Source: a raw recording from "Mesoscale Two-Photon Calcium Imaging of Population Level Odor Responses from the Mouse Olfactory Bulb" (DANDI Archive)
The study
The authors image the glomerular layer on the dorsal surface of both olfactory bulbs in awake, head-fixed Thy1-GCaMP6f mice on a running wheel, and ask how odours are represented across glomeruli during an odour and after it ends. The collection has 12 sessions under two odour protocols.

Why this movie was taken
It is an excerpt of a random-order session (eleven odorants and mineral oil, 1 s each, every 20 s) in a male mouse; it was not chosen for what it shows and may be uneventful. Top panel: GCaMP6f fluorescence (brighter when calcium rises). Bottom panel: dF/F against the mean before the first odour (dark grey none, white a rise, black a fall; -22% to +74%), smoothed, dim pixels damped. Three fields are stitched; black margins were not scanned. Pixels are 5 µm. There are 137 frames, each averaging 6 raw frames (about 0.44 s), from 0 to 59.55 s, in a single plane with no motion or bleaching correction. Trans-cinnamaldehyde: 5.8-6.8 s and 25.8-26.8 s; eugenol: 45.8-46.8 s. Wheel speed is near zero, at most 0.3 (unit not recorded). Breathing is not given.

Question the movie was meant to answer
Does fluorescence change around each odour pulse, where and for how long, and how do the repeated odour and the other odour compare?

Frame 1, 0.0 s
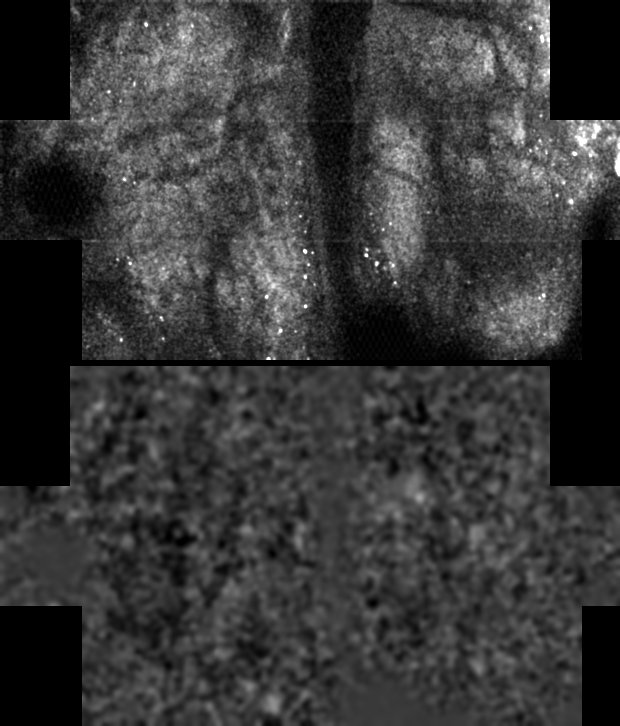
The two olfactory bulbs lie side by side in an awake mouse, separated by the dark midline cleft and crossed by blood vessels that shadow the tissue as dark bands. In the glomerular layer, the axons of sensory neurons expressing the same odorant receptor converge on a glomerulus, where they release glutamate onto mitral and tufted cell dendrites. Local interneurons restrain both the sensory terminals and these output cells. In Thy1-GCaMP6f mice the indicator is mainly in mitral and tufted cells, so the signal reports calcium in the bulb's output neurons, chiefly their dendritic tufts here, rather than in the sensory axons. Each odorant should engage its own set of glomeruli, with excitation in some and suppression in others, and activity may outlast the pulse.

The bulbs are now at rest, almost 6 s before the first trans-cinnamaldehyde. Baseline GCaMP6f gives a diffuse neuropil glow with scattered bright puncta, possibly cell bodies, while dF/F is a mottle of small rises and falls in both bulbs. One weakly raised patch beside the midline in one bulb could be spontaneous, breathing-driven activity, but a single frame cannot separate that from noise, whose grain after smoothing is roughly glomerulus-sized.

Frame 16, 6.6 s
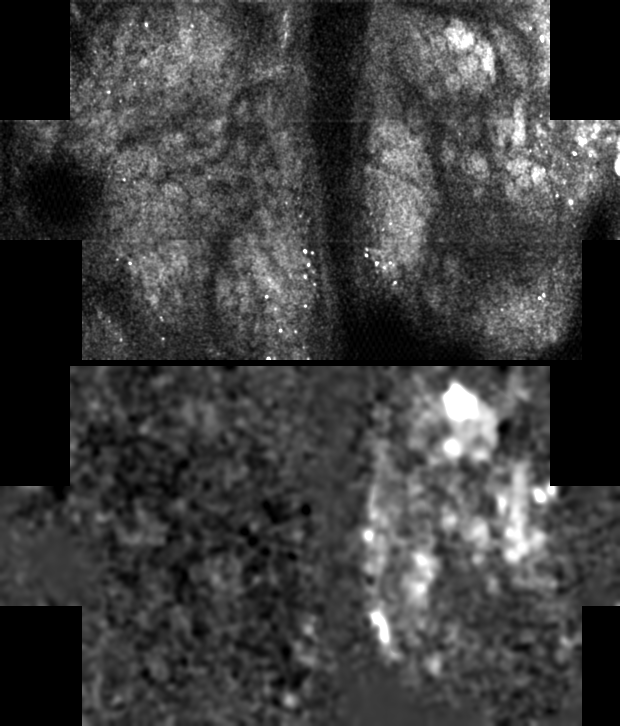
Trans-cinnamaldehyde is probably driving glutamate release from sensory axons onto mitral and tufted cells in one bulb. Both bulbs stayed at baseline through 5.7 s; the weak early patch faded into that variation. At 6.1 s, about 0.3 s into the pulse, GCaMP6f starts to rise in the cluster at one end of this bulb and in a narrow patch at its medial edge, a delay that suits inhalation and transduction. By 6.6 s the strongest end-cluster glomeruli have more than doubled their fluorescence and the edge patch is up by about two thirds, while scattered rounded patches, a lateral streak and a thin rim along the midline have joined. The raw signal shows the same compact units, and the gaps between them suggest selective recruitment of glomeruli.

The edge patch lies among bright puncta, but the tissue between the puncta brightens too, and sideways shift stays within about 2 µm, so movement in the plane is a poor explanation; a small focus change could still add to edge signals.

The other bulb shows at most faint rises. Since receptor maps are roughly matched between bulbs, this asymmetry may reflect unequal airflow through the nostrils or different imaging depth. No clear suppression stands out from noise.

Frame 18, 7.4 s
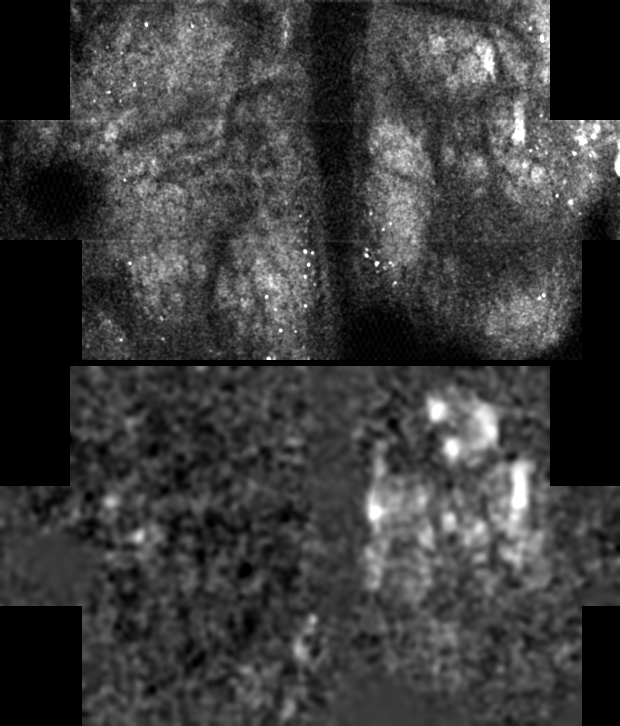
Glomerular output in the responding bulb now differs from unit to unit as the trans-cinnamaldehyde pulse ends. The strongest patch in the end cluster stayed at about twice its resting fluorescence at 7.0 s, just after nominal offset, then fell to about a quarter above rest by 7.4 s. The medial-edge patch shut off with it. Their drive has therefore probably ended, since GCaMP6f can lose most of its signal within one frame once calcium entry stops; periglomerular inhibition could help cut them short. Two compact neighbours remain raised and another at the cluster's medial edge now stands out, while the lateral streak, midline rim and smaller units toward the middle hold their level. Calcium in these thus outlasts the pulse by at least 0.6 s. Odour lingering in the nose, recurrent excitation among tufted dendrites or a separate, continuing input could sustain it.

One set of glomeruli follows the pulse and another does not, so they are probably driven differently. The bulb shifts sideways by no more than about 2 µm, too little to remove a whole glomerulus from view, although a focus change could alter the edges. The opposite bulb still shows only small, inconsistent spots, so the asymmetry holds.

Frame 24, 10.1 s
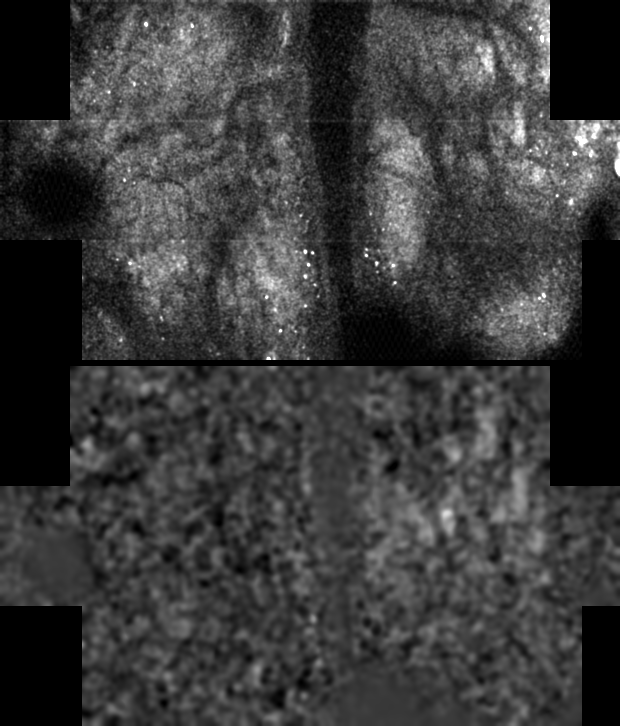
Most of the responding bulb's mitral and tufted cells return almost to rest, but in steps. Calcium in the lateral streak, midline rim and the units between stays high through 8.3 s, drops by 8.8 s, rises again at 9.2 s in largely the same glomerulus-sized patches, then falls to weak remnants by 10.1 s. The output thus outlasts the pulse by about 3 s. GCaMP6f clears within a fraction of a second, so the rebound, if neural, needs fresh calcium entry. Probably an inhalation carried air, perhaps with residual odour, over the receptors again, though breathing is not given; puncta at the opposite bulb's medial edge change in these frames, so a local focus shift could contribute.

Recovery differs between glomeruli. The patch that was strongest at 6.6 s falls to a few percent by 8.8 s and rejoins the rebound only weakly, below a fifth above rest, as does the medial-edge patch. The most medial compact patch of the end cluster fades by 8.3 s and does not return, which may reflect weaker drive or stronger local inhibition. The midline rim and lateral streak rise and fall with the compact units, which makes a calcium contribution there more likely. The opposite bulb shows no sustained response, and no clear post-odour suppression appears.

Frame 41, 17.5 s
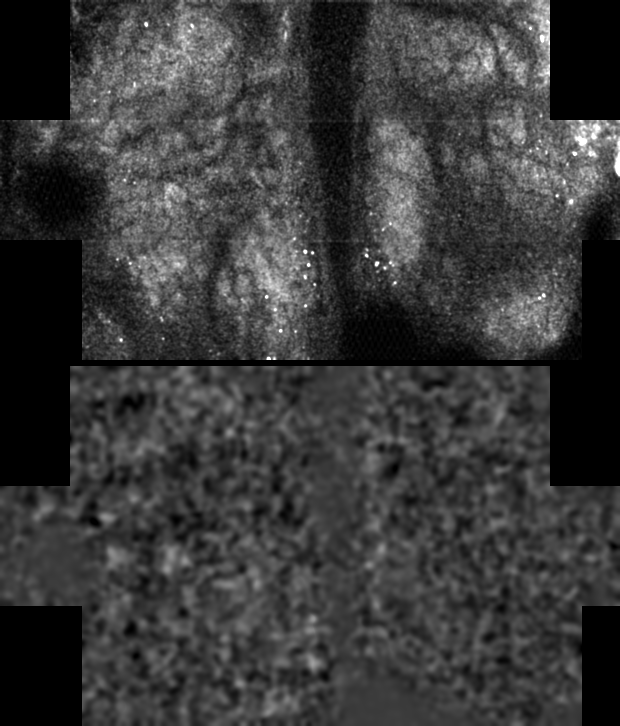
The same bulb becomes active again with no odour being delivered. Its glomeruli settle by 12 s, and the lateral streak and midline rim even dip below their pre-odour level at 12.3-13.1 s, as if output cells that had just been active paused. By 14.0 s, over 7 s after the pulse, fluorescence rises strongly in the lateral streak, midline rim and the lateral part of the end cluster. The rise persists at 14.9 s, largely subsides by 16.2 s and is gone by 17.5 s. Much of the pattern seen with trans-cinnamaldehyde can evidently arise without the pulse. The exceptions are the end-cluster unit that more than doubled at 6.6 s and the medial-edge patch: both now rise by less than a fifth, so they remain odour candidates.

Residual odour carried in by a sniff, or spontaneous or arousal-linked input, could re-excite mitral and tufted tufts. Sideways movement is unlikely, because both bulbs stay in register to within about 2 µm; a focus change cannot be excluded, and bright puncta at the opposite bulb's medial edge flicker. One compact unit in the end cluster remains raised at 16.2 s after the rim and streak fade, so units can stop separately. The opposite bulb shows no sustained response.

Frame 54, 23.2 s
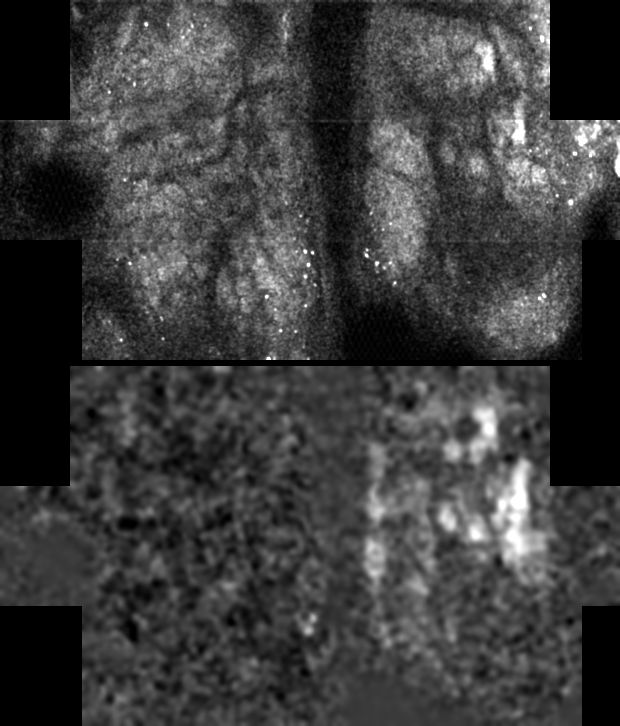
Mitral and tufted cells in the same bulb become active for a second time without an odour, after staying at rest through 22.3 s. Within 0.9 s, GCaMP6f in the lateral streak rises to about the level seen with trans-cinnamaldehyde, still 2.6 s before the next pulse. The lateral part of the end cluster and the midline rim return together with it, along with two rounded units between them that also brighten in raw fluorescence. The end-cluster unit that dominated the trans-cinnamaldehyde response barely rises, so this is not a replay of the whole odour pattern.

Residual odour is now a less likely cause, over 16 s after the pulse and after several quiet seconds. A bout of sniffing could drive these glomeruli: in awake mice, sniff bursts raise mitral and tufted fluorescence across the bulb even in clean air [PMC3610170]. Room odour or arousal-linked input are alternatives. The separate rounded units favour glomerular calcium; vessel lines across the medial tissue look sharper, so a focus change may add to the rim.

The opposite bulb stays near baseline. The repeat pulse may therefore meet an already active bulb, so a rise in the shared glomeruli then need not be odour-evoked.

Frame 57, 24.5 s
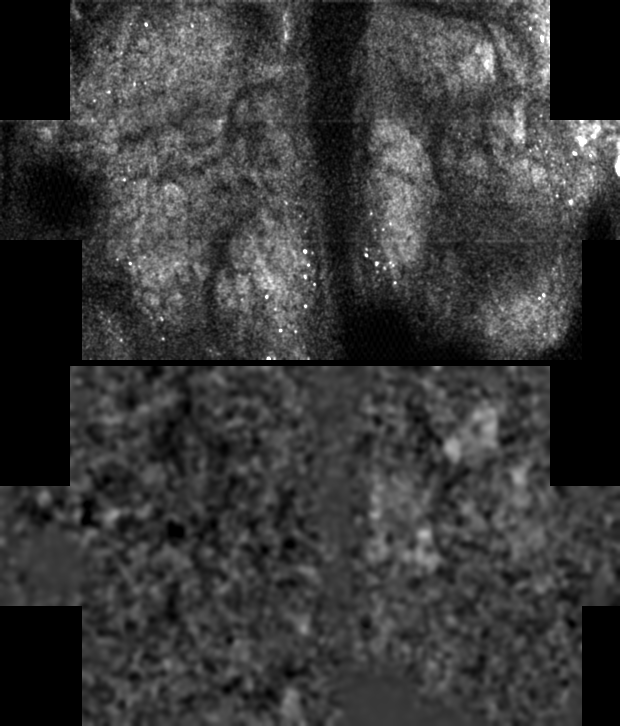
The responding bulb's mitral and tufted cells are settling again, about 1.3 s before the repeat pulse, so this odour-free episode lasted only about 2 s. GCaMP6f falls almost in parallel at first: by 23.6 s the two rounded units between rim and streak and the streak itself have each lost about a quarter of their signal, while the midline rim has lost more and broken up. The units between are down by about half at 24.1 s, when the streak is still clear, and both have nearly vanished by 24.5 s. The end cluster is slowest and then still keeps a weak rise in two compact units. Indicator decay alone should take a fraction of a second, so all of these units, and the end cluster longest, probably receive tapering input, as when a sniffing bout ends. The staggered loss argues against one uniform tissue shift.

A faint rise remains in the medial tissue, with a small patch at its lateral edge beside a vessel, which is not secure. The opposite bulb stays at baseline. My concern about an already active bulb at the repeat pulse is eased, provided this decline continues.

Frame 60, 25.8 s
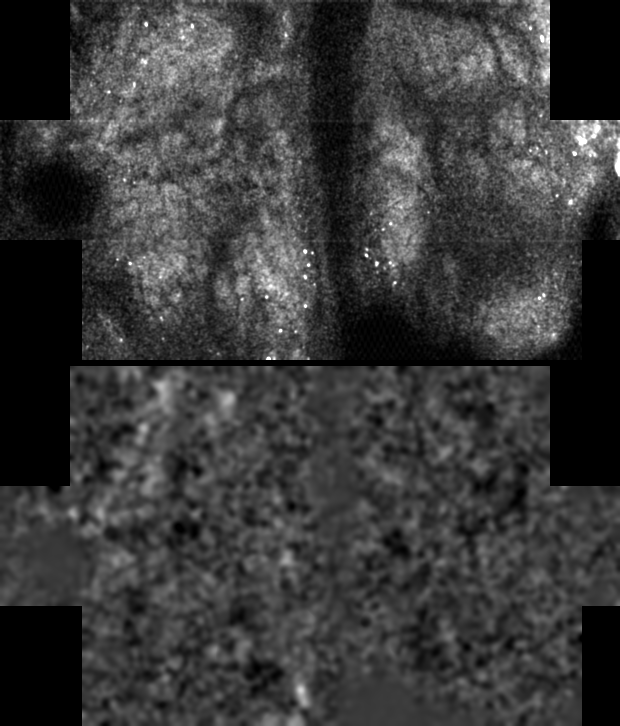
The mitral and tufted cells of the previously active bulb are back at rest as the second trans-cinnamaldehyde pulse begins. GCaMP6f in the end cluster falls to a faint trace by 25.0 s and is at baseline by 25.4 s, and the medial rise is gone too. Whatever drove the odour-free episode has stopped, so my concern that the repeat would meet an active bulb no longer holds.

The lateral streak and the lateral part of the end cluster have dipped slightly below their pre-odour level from 25.0-25.4 s, seen as small dark strips. The same streak dipped at 12.3-13.1 s after the earlier activity, so a brief pause in the output cells that have just fired, by inhibition or loss of tonic drive, is more likely than a chance vessel shift, although the dip is only about a tenth.

The opposite bulb now shows weak scattered patches at the same end and along its lateral side. An odour response is unlikely this early, since odorant must still be inhaled and transduced before glutamate reaches the tufts. They may be spontaneous fluctuation or a small focus change; the tissue has not moved measurably sideways.

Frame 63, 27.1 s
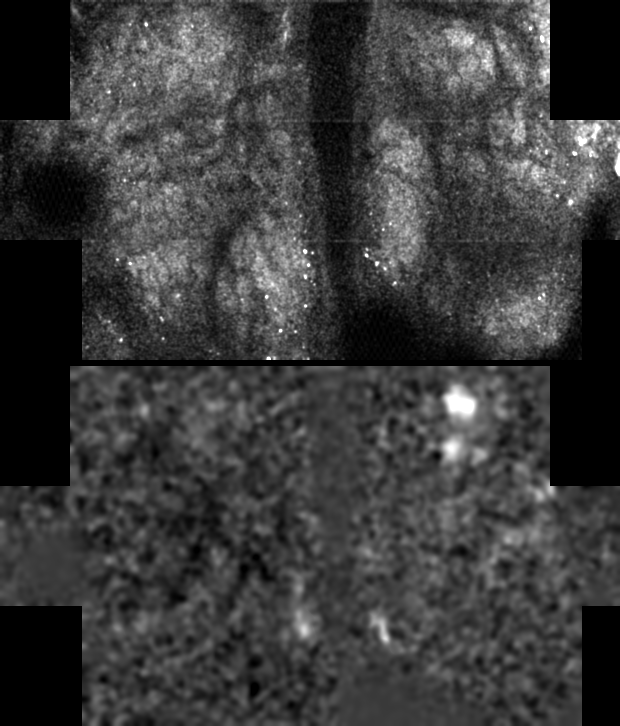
Mitral and tufted cells in the previously active bulb are responding again, this time from rest and in step with the second trans-cinnamaldehyde pulse. GCaMP6f first rises in the end cluster, the narrow medial-edge patch and a few scattered patches by 26.3 s, about half a second after onset, which suits inhalation, transduction and glutamate release. The scattered patches then largely fade, the edge patch peaks at 26.7 s, and the end cluster climbs until, by 27.1 s, just after offset, two compact glomerulus-sized units stand out strongly and are brighter in raw fluorescence too.

The brightest unit is the one that dominated at 6.6 s, now up by about 70%, half its earlier rise or less, and the edge patch rose at both pulses too. Neither rose by more than about a fifth in the odour-free episodes so far. They are therefore good candidates for trans-cinnamaldehyde glomeruli, and the tissue's sideways shift of at most about 2 µm would not produce them. The midline rim and lateral streak barely join in, so the activity they share without odour is separable from this response. The opposite bulb's medial edge brightens for a single frame at 27.1 s on its bright puncta, which is not secure, and its other weak patches fade without a sustained response.

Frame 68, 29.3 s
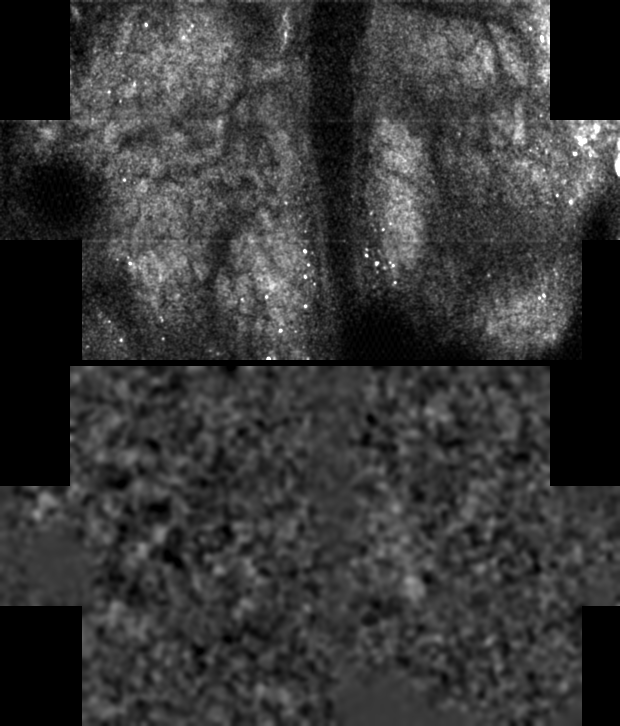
The mitral and tufted cells of the end cluster shut off soon after the second trans-cinnamaldehyde pulse, as their sensory drive probably ends with the cleared odorant. By 27.6 s, GCaMP6f in the two strong units has lost almost half of its peak while weaker signal spans neighbouring units. Only faint remnants are left at 28.0 s, and the cluster is near baseline from 28.5 s. The fall takes about a second, close to what indicator decay plus a little residual input would give, and no rebound follows through 29.3 s.

The unit common to both pulses kept much the same time course: at the first it peaked at 6.6 s and had lost most of its signal by 7.4 s. What shrank is its amplitude, to about half or less. The long tail after the first pulse belonged to the streak, rim and units between, which also become active without odour and hardly took part this time. Weaker sniffing or habituation could explain the smaller peak, but these were the 16th and 17th presentations of the session, so one pair cannot show adaptation. The lateral streak rises briefly at 27.6 s and a unit in the midline rim at 28.0 s, neither securely odour-driven. The opposite bulb shows no sustained response, and no lasting suppression appears.

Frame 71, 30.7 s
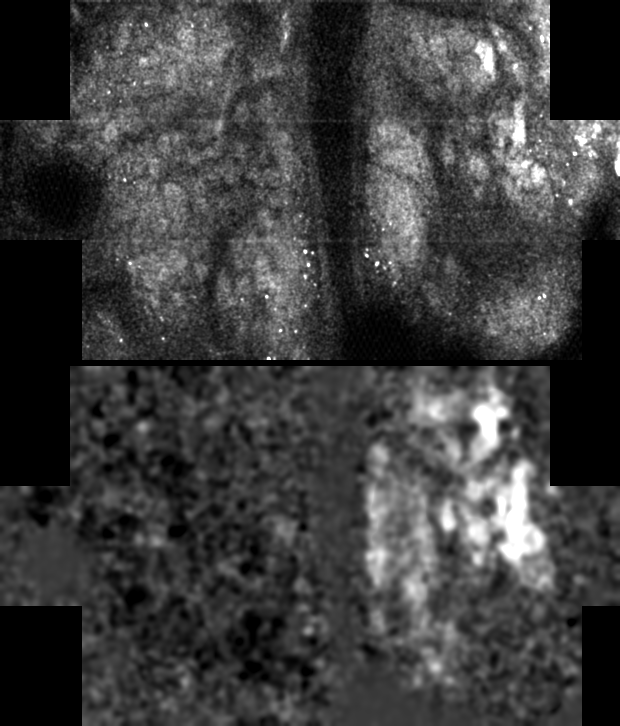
The same bulb's mitral and tufted cells become active for a third time without odour, nearly 4 s after the repeat pulse. They are at rest at 29.8 s, rise faintly in the end cluster and lateral streak at 30.2 s, then surge by 30.7 s, with the midline rim and rounded units between joining. So abrupt and widespread a return from rest suggests a shared drive, such as a sniffing bout or arousal-linked input, rather than lingering odour, though residual odour could add to it.

The lateral streak now includes compact, rounded units that are clearly brighter in raw fluorescence, making glomerular calcium more likely there. Neither bulb shifts sideways by more than about 2 µm and only one brightens, so movement alone is a poor explanation; the opposite bulb darkens by about 4%, which could be either focus change or weak suppression.

Similar broad activity began near 6.6, 14, 23 and 30.5 s. The streak, rim and units between at the first trans-cinnamaldehyde pulse may therefore have belonged to this series. The strongest end-cluster unit and the medial-edge patch again rise only by about a fifth, against far larger rises at both pulses, so they keep their claim to the odour.

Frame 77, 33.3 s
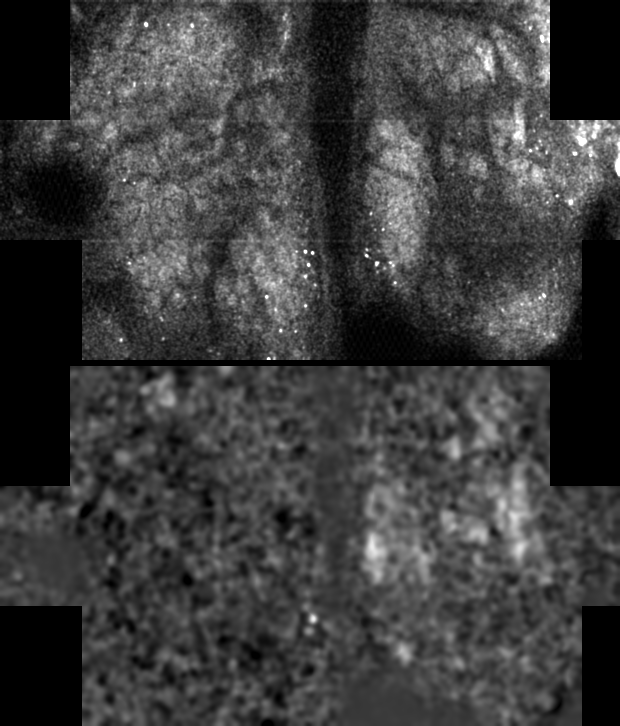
The responding bulb's mitral and tufted cells sustain this odour-free activity for about 3 s so far, in two waves. GCaMP6f partly subsides at 31.1-31.5 s, rises again to a second broad peak at 32.4 s, then falls by 33.3 s to about half in the lateral streak and midline rim and to about a third in the end cluster. Since the indicator clears faster than this, the tufts probably receive renewed input, as when sniffing waxes and wanes; each frame is too long to resolve single sniffs. The rim, streak and units between showed a similar dip, rebound and duration after the first trans-cinnamaldehyde pulse, so their part in it was probably such an episode.

At this second peak the end-cluster unit that responded to both trans-cinnamaldehyde pulses also rises by about half, its largest rise without odour. It is therefore not exclusive to the odorant, although it reached more at both pulses while the streak did not.

At the second peak the medial tissue also fills in behind the midline rim, and one compact unit in the rim stays raised in the same place throughout, so calcium is likely there. That unit and the lateral streak outlast the end cluster, reversing the order at 24.5 s, so offset timing is not fixed for each glomerulus. The opposite bulb stays quiet, and its slight darkening eases without clear suppression.

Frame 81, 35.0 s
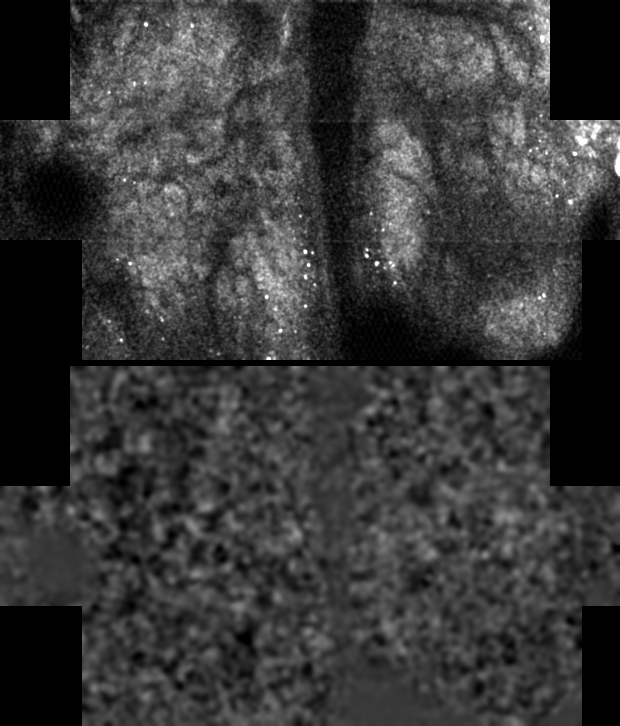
The mitral and tufted cells in the active bulb fire up a third time within the same odour-free episode, then return to rest, so the half-height dip at 33.3 s was only a trough. This extends the episode I put at about 3 s to roughly 4.5 s. GCaMP6f surges by 33.7 s in the lateral streak, the rounded units between, the midline rim and the end cluster, weakens through 34.2-34.6 s and is at baseline by 35.0 s. Peaks near 30.7, 32.4 and 33.7 s are too widely spaced for single breaths in an awake mouse, so they probably reflect repeated sniff bouts or waxing arousal, unless sparse sampling aliases a faster rhythm.

As the streak declines, the end cluster resolves into compact units around a weak centre, suggesting separate glomeruli flanking a less-driven one. That centre was strongly excited at the first trans-cinnamaldehyde pulse, so neighbouring glomeruli probably take their drive from different receptors. Tissue texture changes in both bulbs by 35.0 s, so a focus change may sharpen this final drop, although neither bulb has moved measurably sideways. The opposite bulb still shows no sustained response.

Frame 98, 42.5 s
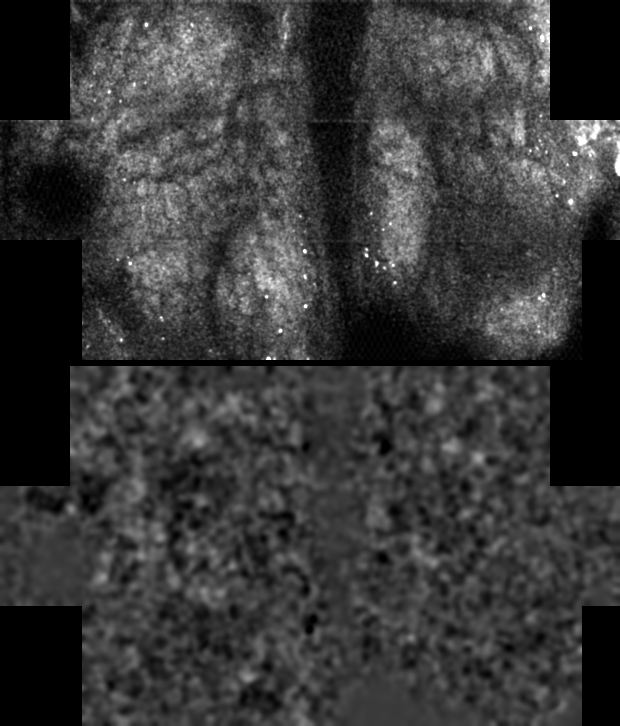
Mitral and tufted cells in both bulbs stay quiet for about 7.5 s, with no broad odour-free episode. In the previously active bulb the lateral streak and the lateral part of the end cluster first sink about a tenth below their pre-odour level, from 35.5 to 38.1 s, then recover by about 39 s. The dip is confined to units that were strongly active until 34.6 s and follows their outline, so their output cells probably pause after prolonged firing, through local inhibition, after-hyperpolarisation or loss of tonic sensory drive. Weaker dips of the streak followed earlier activity at 12.3-13.1 and 25.4-25.8 s, which makes a chance tissue shift less likely.

Episodes began roughly every 7-9 s until now, so another might have been due near 39 s. Its absence argues against a regular rhythm and suits irregular sniffing or arousal.

The other notable changes are isolated spots in different places, the strongest a compact rise in the bulb that has stayed quiet at 41.2 s, gone by 42.5 s. It could be a brief burst in one tuft or cell, but an adjacent dark strip suggests a shifted vessel or punctum. By 42.5 s medial puncta dim, leaving dark dF/F spots that more likely reflect a focus change than suppression.

If this calm holds, eugenol will meet bulbs at rest.

